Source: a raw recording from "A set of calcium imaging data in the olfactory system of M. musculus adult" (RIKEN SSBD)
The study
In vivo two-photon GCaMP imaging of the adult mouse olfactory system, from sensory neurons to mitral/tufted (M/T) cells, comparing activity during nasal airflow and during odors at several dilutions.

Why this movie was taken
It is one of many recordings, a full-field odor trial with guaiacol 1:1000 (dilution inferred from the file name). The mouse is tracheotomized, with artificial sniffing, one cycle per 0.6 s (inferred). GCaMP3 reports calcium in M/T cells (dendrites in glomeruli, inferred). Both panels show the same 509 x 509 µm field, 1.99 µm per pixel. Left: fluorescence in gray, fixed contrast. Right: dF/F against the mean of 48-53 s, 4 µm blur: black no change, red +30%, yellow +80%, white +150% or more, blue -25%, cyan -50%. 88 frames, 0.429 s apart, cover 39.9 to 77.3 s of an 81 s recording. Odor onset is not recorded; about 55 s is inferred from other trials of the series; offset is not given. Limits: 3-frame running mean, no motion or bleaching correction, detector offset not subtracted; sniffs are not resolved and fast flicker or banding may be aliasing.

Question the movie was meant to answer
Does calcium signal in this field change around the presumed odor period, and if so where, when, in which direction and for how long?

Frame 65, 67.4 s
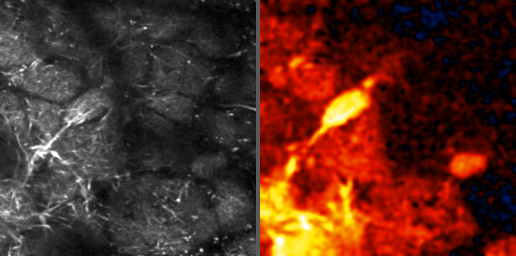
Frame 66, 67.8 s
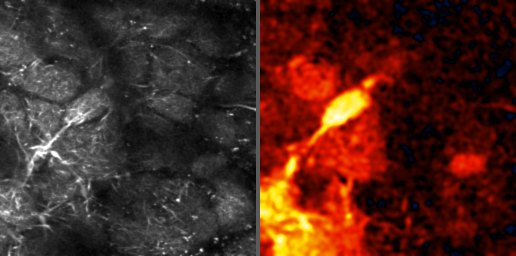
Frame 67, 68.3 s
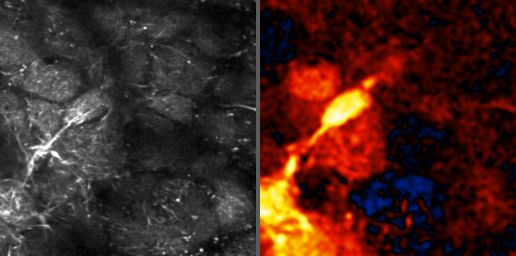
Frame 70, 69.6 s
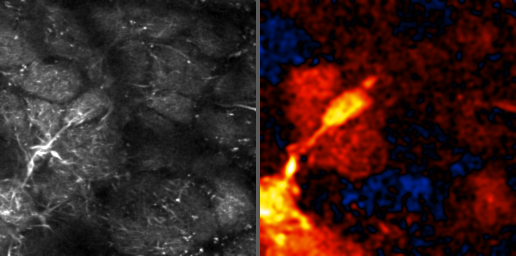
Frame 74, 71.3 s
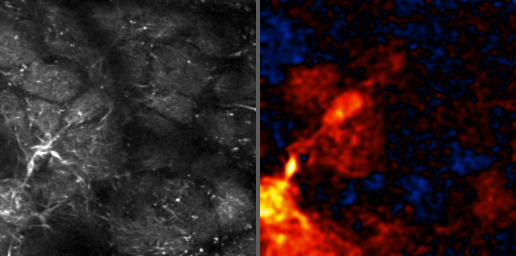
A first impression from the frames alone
One domain's M/T calcium outlasts the presumed odor end by about 10 s while its immediate neighbor shuts off in under 2 s. Frames: both domains respond strongly from 55.4-56.2 s. The neighbor falls from about 75% to 10% at 67.0-68.3 s, while the far domain stays near 75-85% and is still about 40% above reference at 77.3 s, with a sharp border throughout. Established: GCaMP3 decay alone is much faster, and glutamate input can outlast odor in some glomeruli. Inference: a high-affinity receptor with slow odor unbinding, recurrent excitation among tufts, or slow local calcium clearance or buffering. The far domain also climbs slightly (about 73% to 84%) as its neighbor collapses, which pure passive clearance does not explain and lost inhibition would.

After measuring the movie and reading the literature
One smell-responsive patch stays active after the odor
In two of two repeats of the same smell test in one mouse, one patch of the olfactory bulb kept more than half of its calcium signal for about ten seconds after a neighboring patch had switched off within about two seconds, for a reason that these movies cannot settle.

First, what could not be tested: sensory input, spikes, inhibition, other dilutions and other odors were not recorded in anything available, so the cause of this tail is open.

What is seen is firm but small: one domain, two of two trials, one mouse. When most odor-activated glomeruli collapsed at about 67 s, the far lower-left domain did not follow. Its signal was 70% above reference just before, 82% a second after and 40% at 77 s, while its neighbor went from 58 to 8% in under 2 s and then to zero. The second trial, an independent recording, gives 70, 78 and 39%, with a matching map. Neighbors shut off with time constants near 0.5 s; the far domain takes about 12 s, or 6-7 s onto a residual that outlives the movie. Averaging, the reference window, display clipping, motion and saturation do not explain this, though the excerpt's end leaves the decay constant uncertain.

The first reading needs three corrections. The border is 24-64 µm wide. Other domains also outlast the drop, by less. And the offset rise is shared by the oval, lower-right and weakly responding right regions; it is weaker in the second trial.

On cause, fast neighbors rule out general indicator decay, and response size is not enough: peak-matched tiles elsewhere keep about 10% where far tiles keep 63-69%. Slow clearance special to these cells is a serious rival, because the domain also declines slowly during odor. Linear clearance slower than about 6-7 s is excluded by that same decline, and clearance cannot make the signal rise at odor end, in 14 and 11 of 15 tiles. So some continuing drive is the better reading, at about 55%, conditional on linear clearance and a return to baseline. Lost inhibition fits the rise but was not observed; a flow change at the valve is not excluded. The proposed high-affinity receptor could not be tested.

The source paper could not be read; the record does not mention the tail, and Figure S4 may plot this trial. The nearest paper opened reports mitral cells with slow decays and occasional OFF responses after long odors (PMC4219419). What remains new is one domain-wide example beside a fast neighbor. A remembered 2013 report of an odor afterimage, unreadable here, may remove even that. The next test is a dilution series with sensory-terminal imaging in this glomerulus.

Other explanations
1. Slow calcium clearance or buffering in these cells (about 30%, raised after the re-check). For: the same domain falls slowly during odor too (tau 8.5-8.8 s); tau up to about 6-7 s is allowed; the thick process just above shares the slow decay (11-12 s). Against: clearance alone cannot produce the offset rise, and linear clearance of 12 s is excluded.
2. Prolonged sensory input: odor retained in mucus or tubing, high-affinity receptor, slow receptor-neuron shut-off (about 35%, part of the best explanation). For: tail follows a domain; graded tails elsewhere. Against: nothing direct; concentration test impossible.
3. Recurrent tuft excitation or persistent M/T firing (about 20%, part of the best explanation). Not separable from 2.
4. Air-switch or flow change at odor end (about 10% for the tail; about 30% for the offset rise). For: the rise is widespread, and airflow responses are a theme of this dataset. Against: no matching rise at odor onset in the right region; a brief switch does not explain 10 s in one domain.
5. Processing or imaging artefact (under 5%). The 3-frame mean can blur by about 1.3 s, not 10 s. The dF/F reference is shared by all domains, and the gray panel, which has no dF/F, shows the tail. The un-subtracted offset and black level change percentages, not decay times. Clipping at 150% hides peaks only. The excerpt ends before recovery, which leaves tau uncertain. Motion, saturation and splicing: a check.
6. Layers mixed in depth: the strip at x 40-80, y 228-252 drops by half fast and then slowly; this can widen the border but not create the far tail.

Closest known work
NEAREST OPENED: PMC4219419 (Adam et al. 2014). Two-photon imaging of mouse bulb, 1 s and 15 s odors. Mitral cells have heterogeneous dynamics, some with slow rise and slow decay, and occasional OFF responses; tufted cells adapt fast, with no OFF responses in almost 1000 cell-odor pairs. Same: slow kinetics and offset rises after a long odor. Left as new here: only that a whole dendritic domain, 2 of 2 trials, keeps over half of its signal for 10 s beside a neighbor that stops in 2 s.
PMC3578271 (opened): OFF and inhibited responses in juxtaglomerular cells; other cell class, no domain-wide tail in passages read.
PMC3610170 (opened): M/T GCaMP2; offset responses in awake mice can come from sniff bursts. Here breathing is artificial (inferred).
PMC8092659 (opened): cites prior work in which loss of a calcium exchanger prolongs receptor-neuron currents; a precedent for slow input termination only.
PMC6397952 (opened): M/T cells selective for concentration decrements; bears on the rise, not the tail.
PMC4585128, PMC5951802 (opened): decline during long odor; no long tail in passages read.
PMC4080262, PMC5890244, PMC9352350, PMC8127944, PMC11908152 (opened): no matching result in passages searched.
LEAD FROM MEMORY, not read: Patterson, Lagier and Carleton, PNAS 2013, odor afterimage in the bulb. The title search did not return it and an id guessed from memory was not in the open collection. If remembered correctly, it is closer than any paper opened.

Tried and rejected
Drift, saturation, splice and duplicate file: rejected. Offset rise unique to the far domain: rejected. Linear clearance of 8 s or more: rejected; 6 s or less: not rejected.
WITHDRAWN from my first draft: the peak-matching from the color panel, including the comparison with the small right glomerulus, because both are clipped there; replaced by the gray-panel match. Also withdrawn: the argument that a fall during odor counts against slow clearance. That fall is itself slow (tau 8.5-8.8 s), so it partly favors clearance.
WEAK OR INCONSISTENT: the four-frame rise test gives +6.4 points in trial 7 but only +1.8 in trial 8 (null SD 0.8 and 0.5), and 14/15 against 11/15 tiles rising. For the thick process the sign differs (+6.8, -2.2), and for the spindle it is negative (-6, -11), so I claim no rise by that test for either. The fraction of the whole field rising differs between trials (207 and 115 of 961 tiles).
A fit of the big neighboring glomerulus gave tau 0.05-0.07 s with errors as large, below what the smoothing resolves; not used.

